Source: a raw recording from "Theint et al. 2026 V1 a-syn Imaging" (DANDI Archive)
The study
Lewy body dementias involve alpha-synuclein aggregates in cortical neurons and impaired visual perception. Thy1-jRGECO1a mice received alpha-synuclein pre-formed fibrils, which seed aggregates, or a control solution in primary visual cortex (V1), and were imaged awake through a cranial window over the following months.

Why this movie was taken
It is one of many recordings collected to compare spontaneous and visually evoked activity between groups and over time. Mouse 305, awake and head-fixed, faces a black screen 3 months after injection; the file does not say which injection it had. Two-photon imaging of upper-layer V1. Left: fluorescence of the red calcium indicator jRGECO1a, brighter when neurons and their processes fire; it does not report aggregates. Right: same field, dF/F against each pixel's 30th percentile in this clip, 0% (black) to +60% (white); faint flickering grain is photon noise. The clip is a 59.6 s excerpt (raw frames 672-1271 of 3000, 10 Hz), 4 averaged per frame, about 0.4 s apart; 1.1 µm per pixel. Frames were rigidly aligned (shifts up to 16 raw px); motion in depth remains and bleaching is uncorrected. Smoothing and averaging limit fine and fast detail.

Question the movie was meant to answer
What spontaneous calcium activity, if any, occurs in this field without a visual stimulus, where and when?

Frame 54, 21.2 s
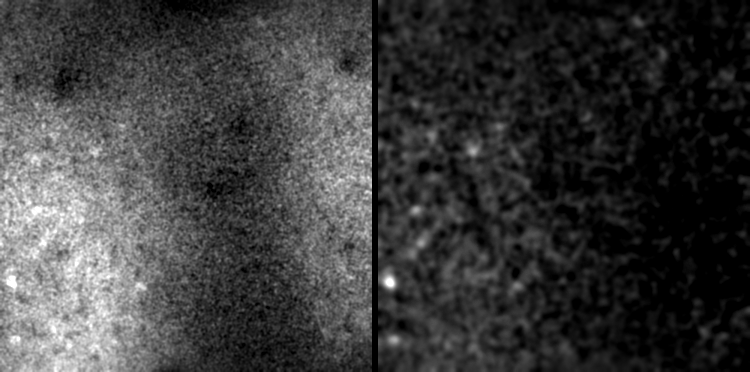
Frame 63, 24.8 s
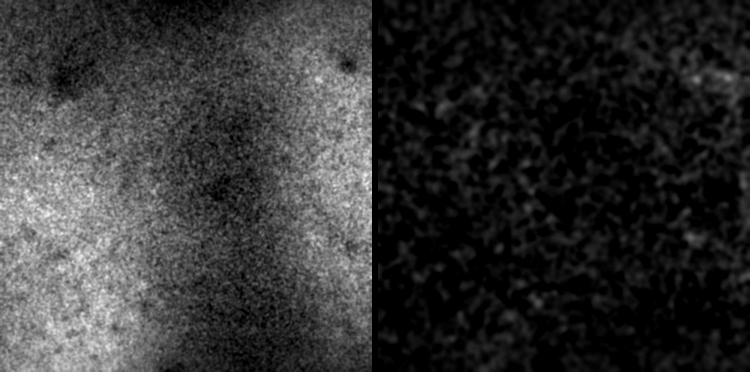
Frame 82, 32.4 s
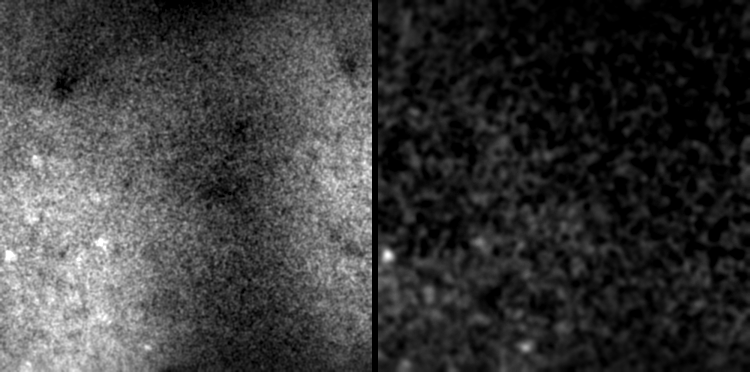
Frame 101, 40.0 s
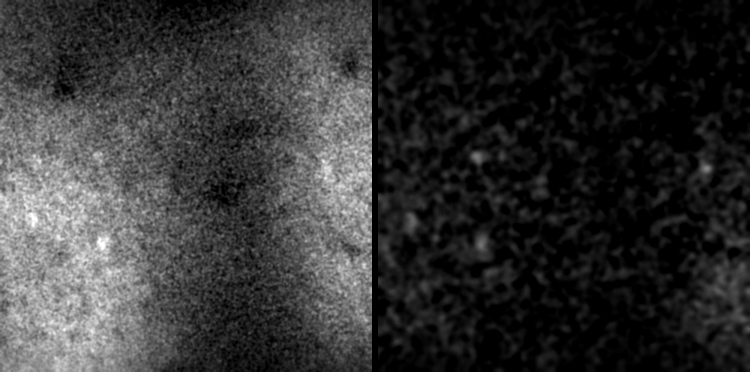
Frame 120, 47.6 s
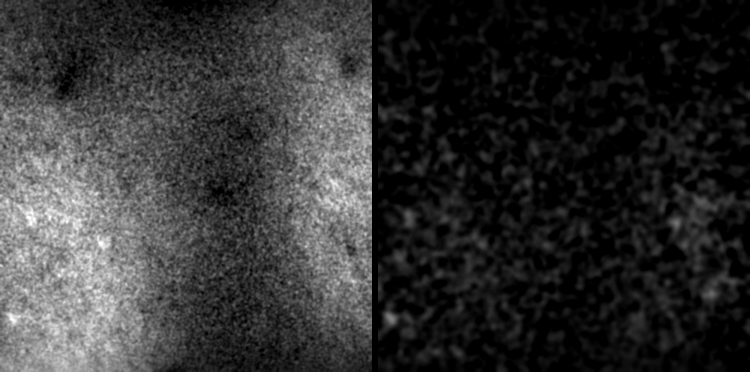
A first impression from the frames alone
The same second structure glows twice just as the recurring neuron fades, once with a bridging streak. Frames: at 18.4 s the recurring cell is dimming, a thin curved streak runs from it toward a second spot, and that spot is brighter than the cell. At 49.2 s a spot reappears at what looks like the same place, again when the recurring cell has just fallen to a trace. The notes treated 18.4 s as isolated. Inference: a follower neuron, a shared input with delay, or another part of the same neuron (a thick dendrite or branch point) that retains calcium longer. Two cases may be chance.

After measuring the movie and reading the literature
Second spot real; no link to neighbour shown
A second small spot in this mouse's visual cortex really does glow twice around the time a brighter neighbour dims, but it also glows at other times, and the faint line joining the two in one frame is no stronger than lines found elsewhere in the image grain.

What could not be done comes first. The full 10 Hz recording and a z-stack, which would test a lag and trace a process, were not available, and the source paper could not be opened. The tests below rest on two one-minute clips from one mouse.

In the visual cortex of an awake mouse facing a dark screen, one neuron fires in bouts. The first reader saw a second spot, about 82 µm away, glow twice as that neuron faded, once joined by a thin streak, and suggested a follower, shared input, or another part of the same cell.

The second spot is real and recurs in one place, including in a separate recording of the same field. Its timing is less special than it looked. It follows 2 of 4 usable bout ends here and 1 of 4 in the gratings recording. Its bout-end score is p=0.043 in the movie that suggested the idea, but p=0.16 in the independent one. It has six events; four overlap the neuron's bouts, where about two are expected by chance, p=0.14. The event at frames 45-51 begins with the neuron rather than as it fades, and the spot also glows in frame 2 and from frame 106 with the neuron near baseline.

These results fail to show a link; they do not prove independence. Simulated shared drive would have been detected in only 65% and 27% of cases. The spot does co-vary with a third location in both recordings, r=0.22 and 0.39, so a correlation can be found by the same measurement. That is a weak, partly post hoc pair.

The streak is clear in one frame. The brightest path between the two spots is matched in 41% of placements when the endpoints are shifted within that frame, although a looser random-pair comparison gave 3.5%. An added line is recovered reliably only at relative amplitude 0.10 or more; at 0.06 it usually is not, so a very faint process cannot be excluded.

Averaging four frames, smoothing and a clipped display could turn grain into a line, and hide order within 0.4 s. The short excerpt limits the bout count. Motion in depth may shape the neuron's apparent fading, since its brightness follows frame similarity (r=0.23).

One shared neuron is unlikely, because tuft events in V1 layer 5 are nearly always seen in the soma (PMC6974354). Intermittent coactive cells are ordinary in V1 (PMC8376248). The treatment of this mouse is unknown, so nothing here bears on alpha-synuclein. The hand-over is best treated as unproven coincidence.

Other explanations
1. Shared drive, B sometimes outlasting A: about 15%. B rises with A in frames 44-45, and a B event overlaps A's onset at frames 20-21 with gratings. Against: onset score p=0.14 and 0.50. Power was only 65% and 27% for a strong simulated effect, so this is not excluded.

2. B follows the end of A's bouts: about 5%. 2 of 4 ends here, 1 of 4 with gratings, p=0.16 in the independent recording. Few ends, low power.

3. Another part of the same neuron: about 2%. B is active in frame 2 and from frame 106 while A is near baseline, and is near zero through A's 5.6 s bout at frames 26-39. Layer 5 tuft events are almost all seen in the soma (PMC6974354). Somatic bouts without tuft signal are allowed there.

4. Motion in depth: about 3% as the origin of B. Residual depth motion is uncorrected; A does track frame similarity (r=0.23), which may shape its apparent fading, while B does not in the main movie (r=0.03) and runs opposite with gratings (r=-0.44).

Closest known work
Nearest: PMC8376248 (opened at passages), coactive ensembles in spontaneous activity of awake mouse V1, tested by circular shifts. Same: intermittently coactive cells. Differs: large populations; here one pair that fails such tests. Nothing is left as new.

PMC6974354 (opened at passages): soma-tuft coupling in V1 layer 5; bears on the same-neuron rival.

PMC8643497 (opened at passages): awake cortex after alpha-synuclein seeding; pair correlations unchanged when stationary, raised during whisking. Different area and injection site; no hand-over.

PMC12894744 (opened at passages): single-neuron stimulation recruits others in mouse visual cortex; causal, within a 132 ms response window.

PMC9925052 (opened at passages): model of follower neurons, constrained by turtle-cortex statistics.

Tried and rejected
Corrected from my first draft: 'independent' and 'unlinked' were too strong; frames 26-39 are not A's longest bout (109-123 is, and it contains a B event); 'surrounding structures do not brighten with B' was wrong, since a spot near (140,285) does.

Raw traces with a background ring were replaced by locally registered ones. One script failed. Cross-correlation (maximum r=0.20, p=0.30) is uninformative, as an injected follower gave p=0.24. In the gratings movie it reaches r=0.40 at lag 10, p=0.08. The chance rates in the other movies (6-11% of pairs) used a similar, not identical, bout rule, and without local registration outside the main movie. The bright second spot nearer A in frame 124 is a different cell at (77,224). Events at frames 113-114 centre 4-6 px left, so a neighbouring source may contribute.

